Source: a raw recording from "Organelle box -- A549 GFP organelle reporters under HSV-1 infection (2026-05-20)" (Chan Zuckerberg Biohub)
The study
Live A549 human lung adenocarcinoma cells, each well carrying one GFP-tagged organelle marker, were left uninfected or infected with mCherry-tagged herpes simplex virus 1 (HSV-1) at MOI 3 and imaged every 3 h on a spinning-disk confocal. The collection follows organelles with and without infection.

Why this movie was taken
It is one of 9 uninfected control fields (well D5) for the RAB11A marker, to compare with 16 infected fields (well C5). Nobody chose it for what it shows; it may be uneventful. Four panels of one field: top left, GFP-RAB11A (recycling endosomes), a maximum projection that may not span the cells' whole depth; top right, label-free phase, one plane; bottom left, the virus's mCherry channel, one plane (no virus was added here); bottom right, Hoechst (DNA), one plane. Eight frames, at 0, 3, 6, 9, 12, 15, 18 and 21 h after virus was added to the infected wells. 0.349 µm per pixel. Fluorescence has fixed contrast and gamma 0.7; the brightest parts can saturate. No correction for bleaching, drift or focus. Cells can move, divide or detach unseen between frames, and fields of one well may overlap.

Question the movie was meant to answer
Without virus, do the RAB11A signal, the cells and their nuclei change over 21 h, and if so how?

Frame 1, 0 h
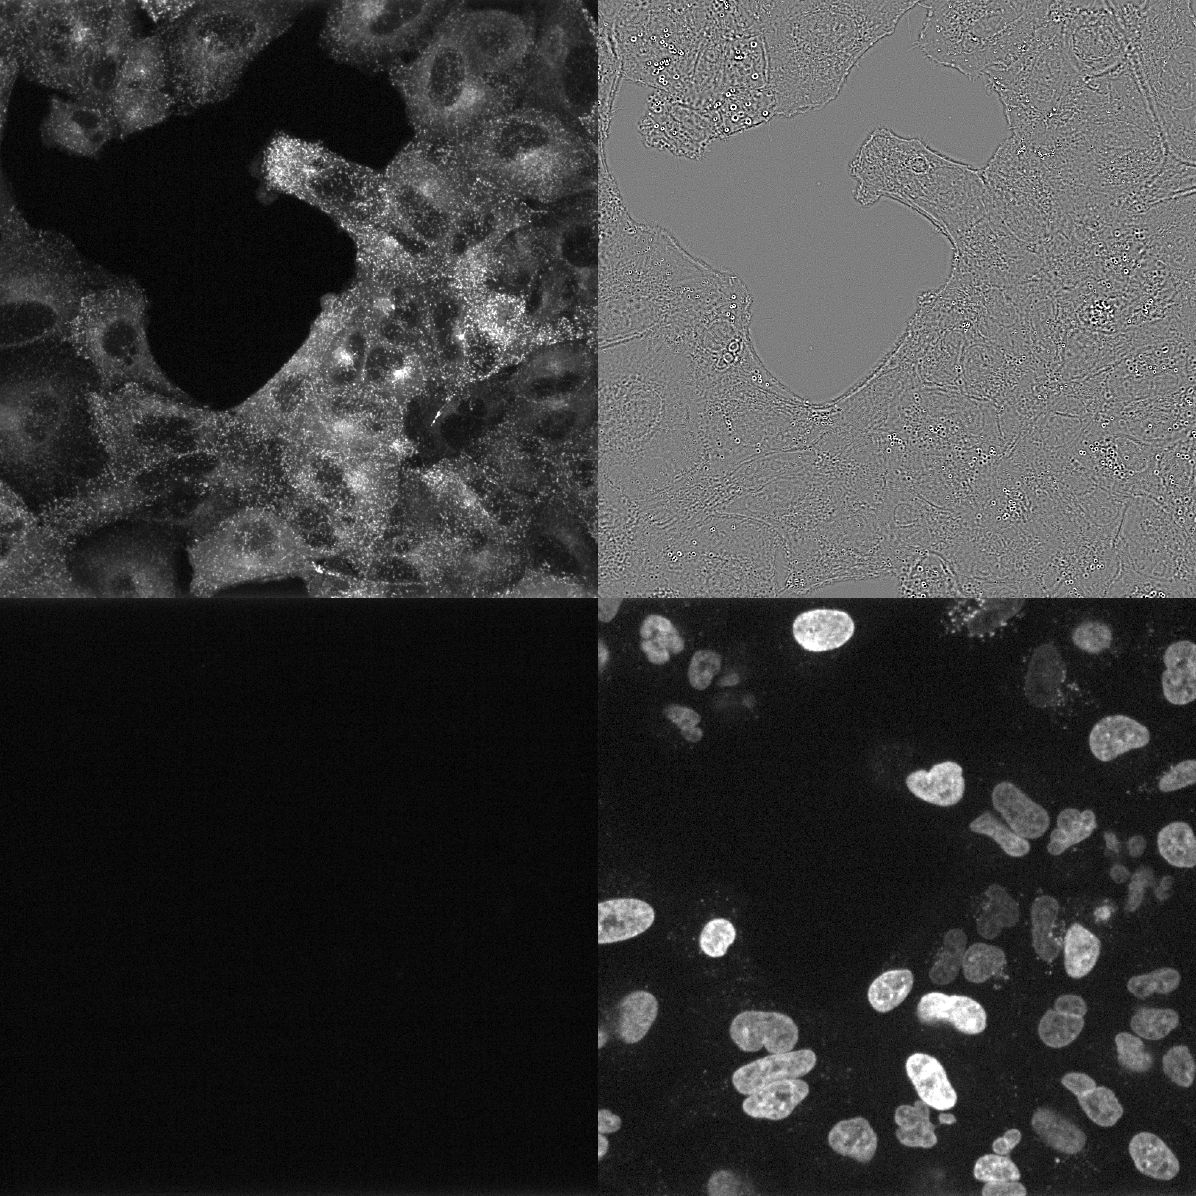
These A549 lung epithelial cells form a spread sheet around a cell-free gap, and the experiment asks how their recycling endosomes behave over 21 h without virus. RAB11A is a small GTPase: in its GTP-bound form it sits on recycling endosomes and recruits effectors and motors that return receptors and adhesion proteins to the plasma membrane, while the GDP-bound form can be held in the cytosol. In other cells, these carriers gather near the microtubule-organizing centre and spread outward along microtubules.

Both arrangements are present now. GFP-RAB11A marks scattered puncta and brighter juxtanuclear clusters over a diffuse cytosolic haze that largely spares nuclei. Its level differs widely between neighbours, probably from uneven expression and cell thickness. One cell extends into the gap with puncta crowded toward its free end, perhaps recycling membrane and integrins there, although a thicker cell end would also project more puncta.

The nuclei are already heterogeneous: many are smooth ovals with textured chromatin, others are lobed or accompanied by small DNA bodies resembling micronuclei. Such irregularity therefore needs no virus; it probably reflects this cancer line's faulty chromosome segregation, with some dying cells possible. Hoechst brightness varies with DNA content, dye uptake and focal plane. The mCherry channel is essentially empty, as expected.

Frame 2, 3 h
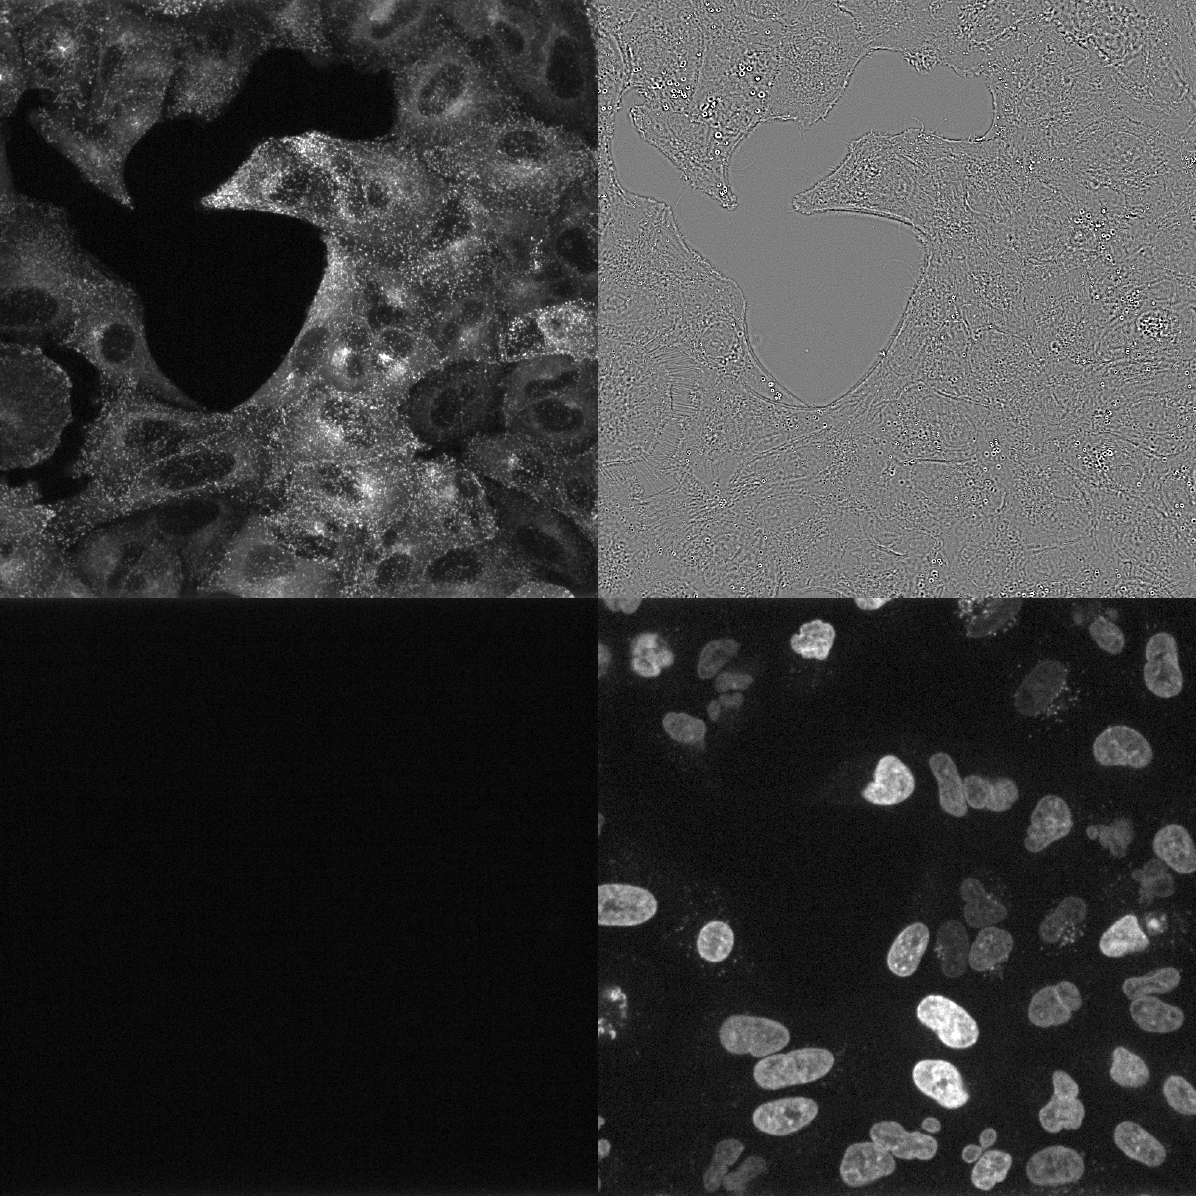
Without virus, the sheet is migrating into the gap. The cell that already protruded has drawn out a pointed tip about 20 µm ahead; its notched nucleus and the two nuclei behind it moved 15-20 µm, with those deeper in the sheet moving less. Trailing cells probably follow through their junctions as the front cell pulls on the substrate. RAB11A puncta still crowd its tip, which fits recycling toward the leading edge, though cell thickness could also contribute. Across the gap, a compact cell has stretched into a tapered protrusion.

Elsewhere, a large, weakly labelled cell at the field's edge has entered mitosis. Its oval nucleus is gone, replaced by separate, condensed chromatin clumps in a partial ring, as in prometaphase. It has rounded to about 40 µm, leaving a RAB11A-free crescent crossed by fine striations in phase, probably retraction fibres that keep it tethered. Its compact RAB11A cluster has loosened, while puncta dot its rim.

Near the gap's upper edge, a smooth bright nucleus has been replaced by a smaller, lumpy one with another bright nucleus nearby, possibly a missed division. In other cells, RAB11A clusters persist.

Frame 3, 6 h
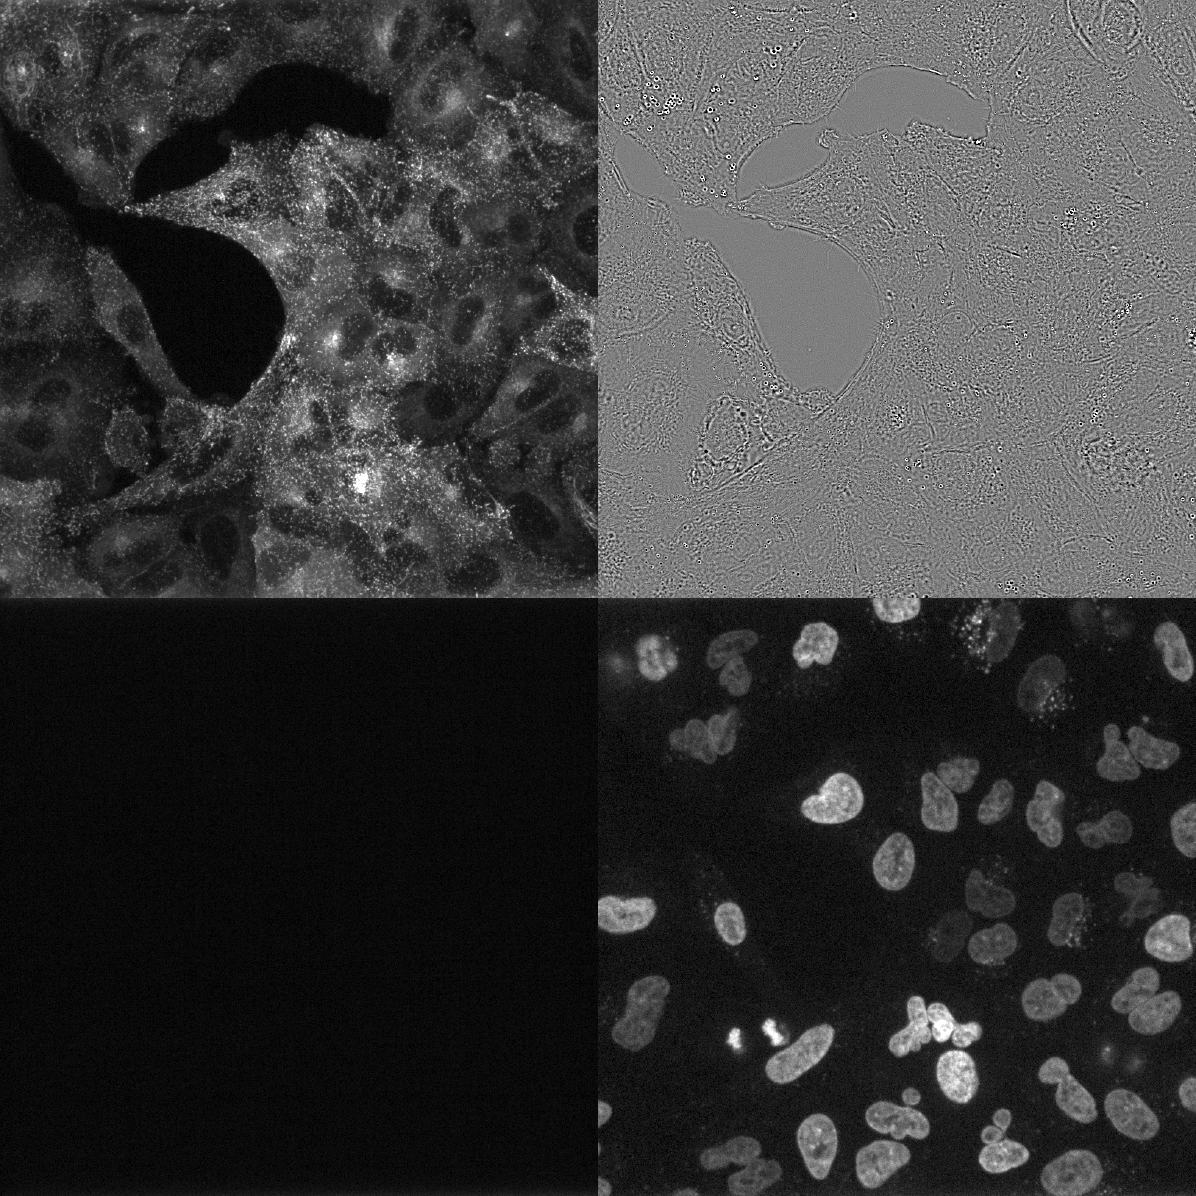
The uninfected sheet keeps dividing while it closes its gap. Below the gap, where three interphase nuclei lay close together, one cell is in mitosis: two compact, intensely Hoechst-stained chromatin masses sit about 13 µm apart in adjoining cell bodies, thick in phase. This fits late anaphase or telophase, when the spindle has separated the chromosomes and cytokinesis divides the cytoplasm. Nearer the far margin, two small blurred chromatin masses lie above the focal plane in a granular, thick cell, probably a second separating pair. The large cell that was rounded at 3 h has respread over its crescent, and its chromatin is back in a long, lobed nucleus, so it left mitosis alive.

Deeper in the sheet, a smooth, bright nucleus has given way to two adjoining groups of lobes with textured chromatin, so a completed division with uneven nuclear reassembly is likelier than apoptosis. A RAB11A cluster over the neighbouring oval nucleus has become brighter and more compact, probably recycling membrane gathering around the microtubule-organizing centre.

The front cell's tip has advanced about 20 µm to meet the opposite cell, its nucleus following, and bridges the gap. Whether they have formed junctions is not visible.

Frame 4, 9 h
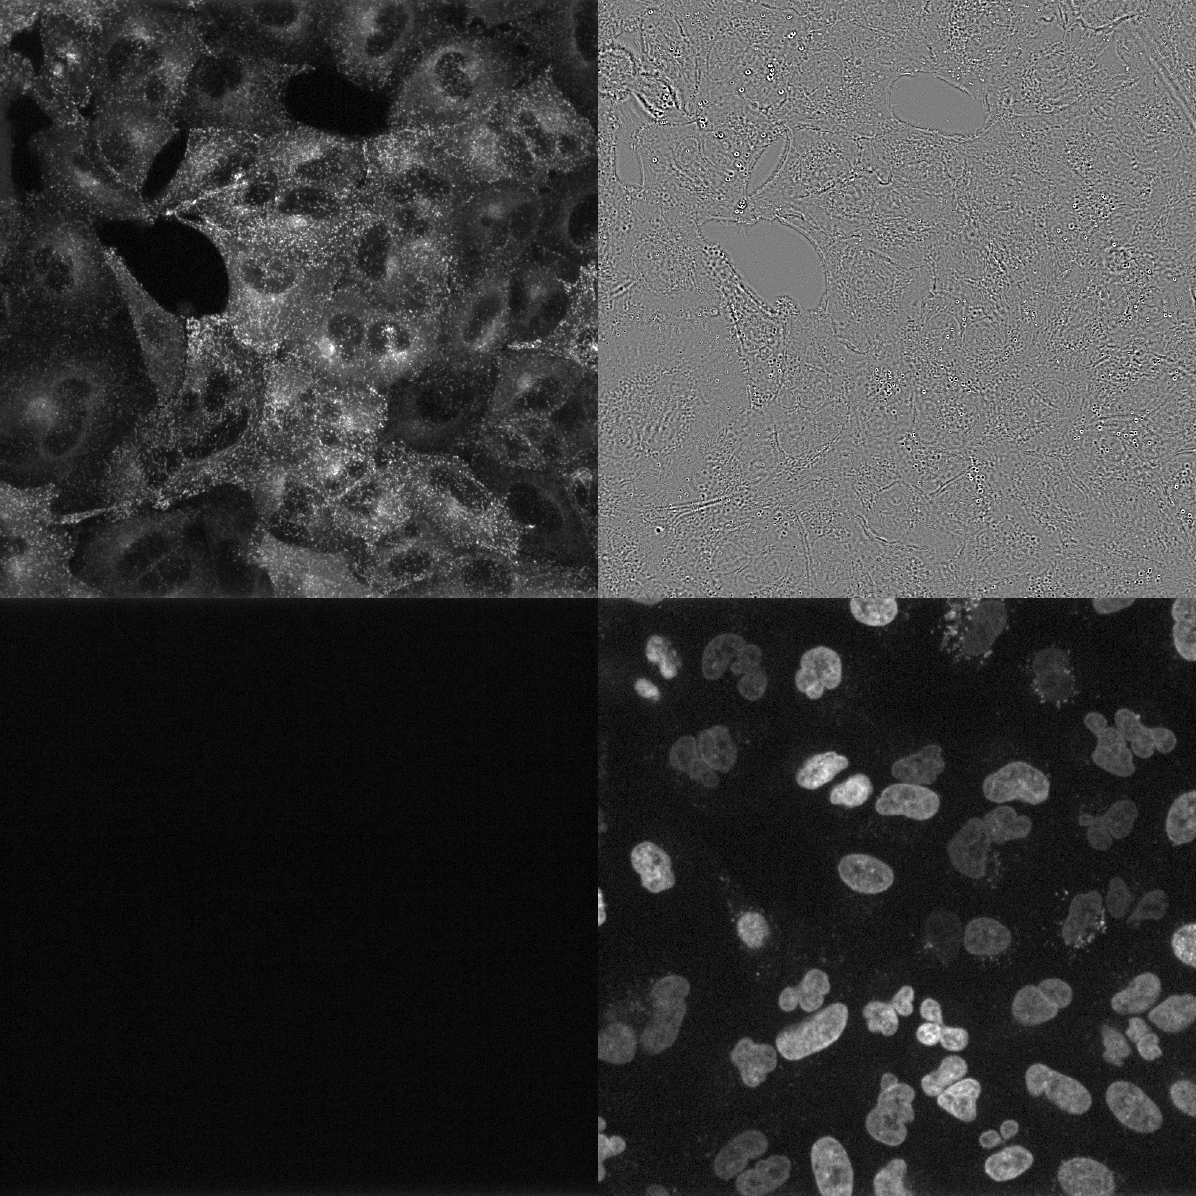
Divisions and spreading are both helping the uninfected sheet close its gap, now separate pockets. The pair caught separating at 6 h has re-formed two interphase nuclei, about 30 µm apart and both lobed, as expected if chromosomes rejoin a nucleus unevenly after mitosis. Two small lobed nuclei also lie where the blurred chromatin pair was. The bridging front cell's notched nucleus has been replaced by two smaller, equally bright nuclei, so this cell probably divided between frames. A RAB11A-rich streak running from the bridge to near them may mark a new cell border; RAB11 and its effector FIP3 support cytokinesis in other cells (PMC3310825), but overlapping edges could look the same.

In the large cell that rounded at 3 h, two nuclei now flank one compact RAB11A cluster with no visible border between them. It may have failed cytokinesis, though it was cut by the field's edge and could have been binucleate before. Its recycling compartment has regathered since mitosis.

The deeper lobes have moved apart as two groups, supporting two lobed daughters. Beside them, a bright oval nucleus has become two, while the intense RAB11A cluster over it has dispersed. That cluster may therefore have been pre-mitotic gathering at the centrosomes.

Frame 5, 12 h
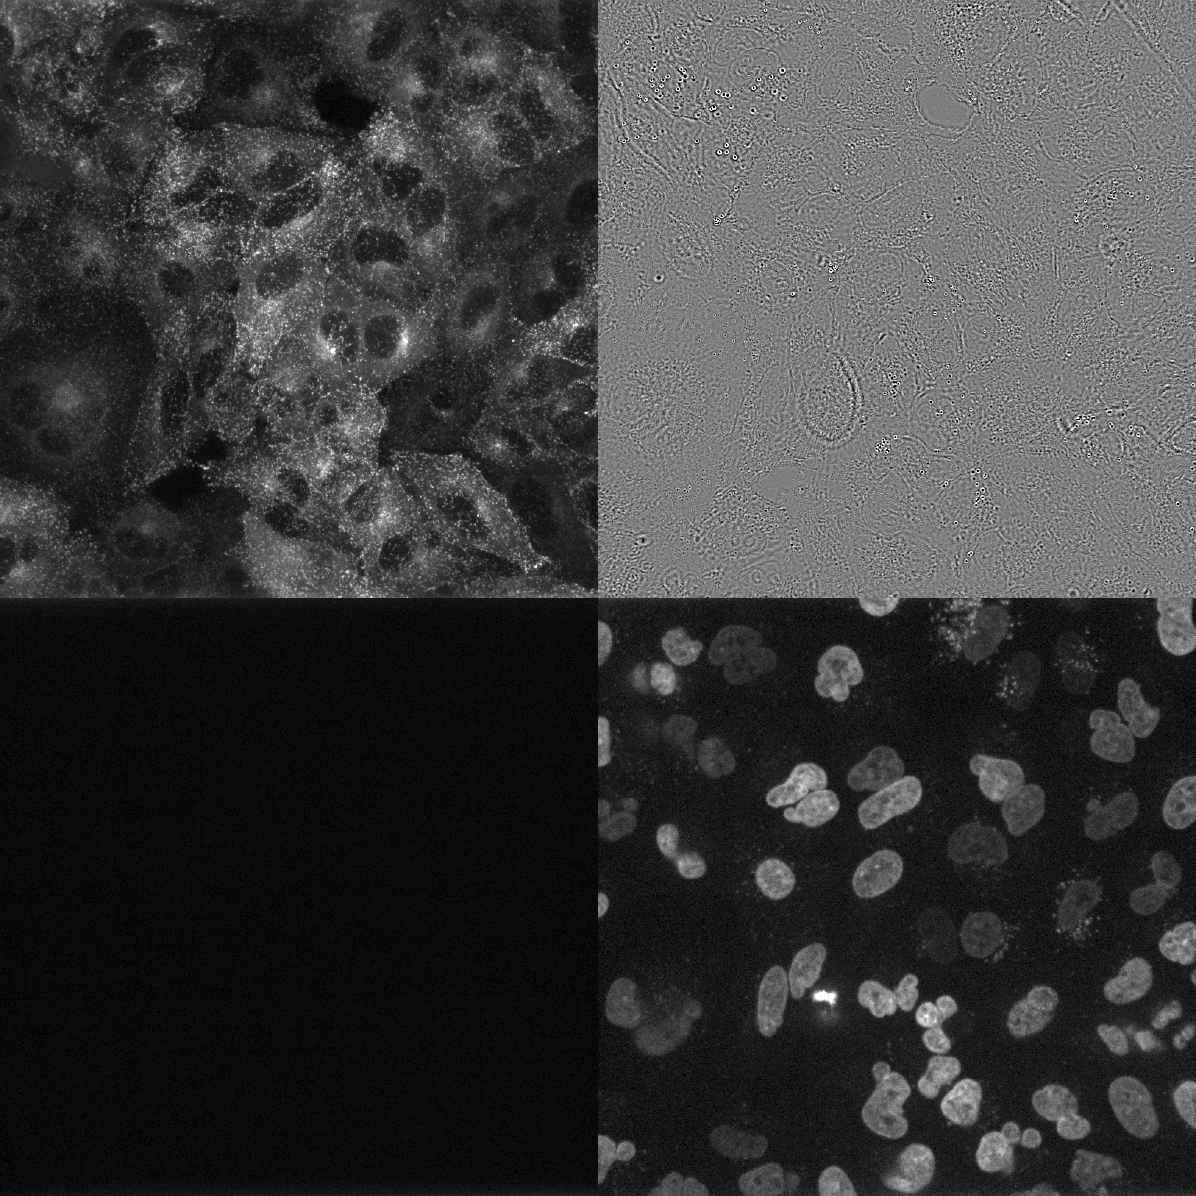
The uninfected cells have now spread over most of the gap, and proliferation continues. RAB11A-positive cytoplasm covers the largest pocket, an interphase nucleus lies where bare substrate was, and the upper pocket has shrunk. A small RAB11A-poor, smooth patch in the lower sheet may be a new opening left by a retracting cell. The large cell that rounded at 3 h remains binucleate, its two nuclei still flanking one RAB11A cluster.

Below the closed gap, a rounded, thick-edged cell holds one compact, intensely stained chromatin bar about 8 µm long. It is probably a metaphase plate viewed edge-on, its chromosomes held by the spindle, and may derive from the large oval nucleus seen nearby at 9 h. The two nuclei beside it are smooth ovals; if they are the lobed daughters of the 6 h division, lobing can resolve as a nucleus regrows.

The front cell's two nuclei have enlarged, as expected when post-mitotic chromatin decondenses, but lie side by side, so incomplete cytokinesis remains possible. The deeper clusters stay lobed. Near the top, extranuclear Hoechst puncta surround more dim nuclei, perhaps dye trapped in lysosomes. RAB11A puncta and juxtanuclear clusters persist elsewhere.

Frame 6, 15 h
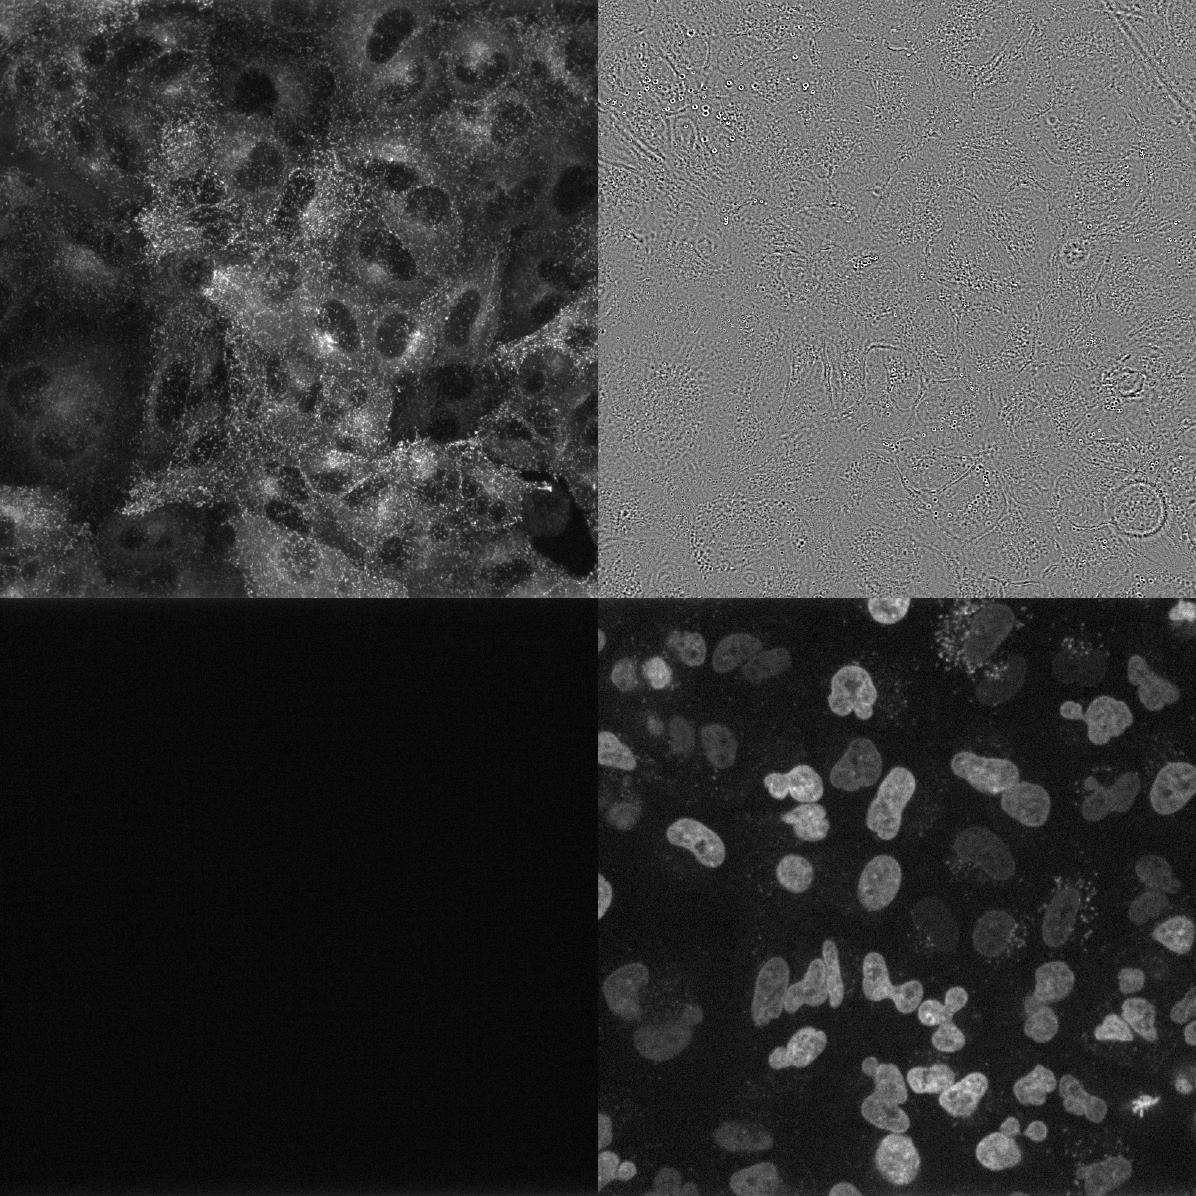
The uninfected sheet has closed its remaining upper pocket, and its cells are still dividing. The metaphase plate is gone. Where one plate sat beside two interphase nuclei, there are now four decondensed nuclei, some slender or lobed, so the cell most likely completed anaphase and rebuilt two daughter nuclei, although cells may have shifted unseen.

Toward the lower margin, where a large oval nucleus lay, another cell has entered mitosis. Its condensed chromosomes show projecting arms, which fits prometaphase, and it has rounded to about 16 µm across. Its RAB11A signal is a dim haze beside a new RAB11A-poor crescent, probably left as it or a neighbour retracted.

A RAB11A-rich protrusion has spread over the lower opening, again linking puncta with an advancing edge. By contrast, a pair of dim interphase nuclei keep their bright juxtanuclear clusters in the same places, so recycling compartments remain stably positioned in these non-dividing cells.

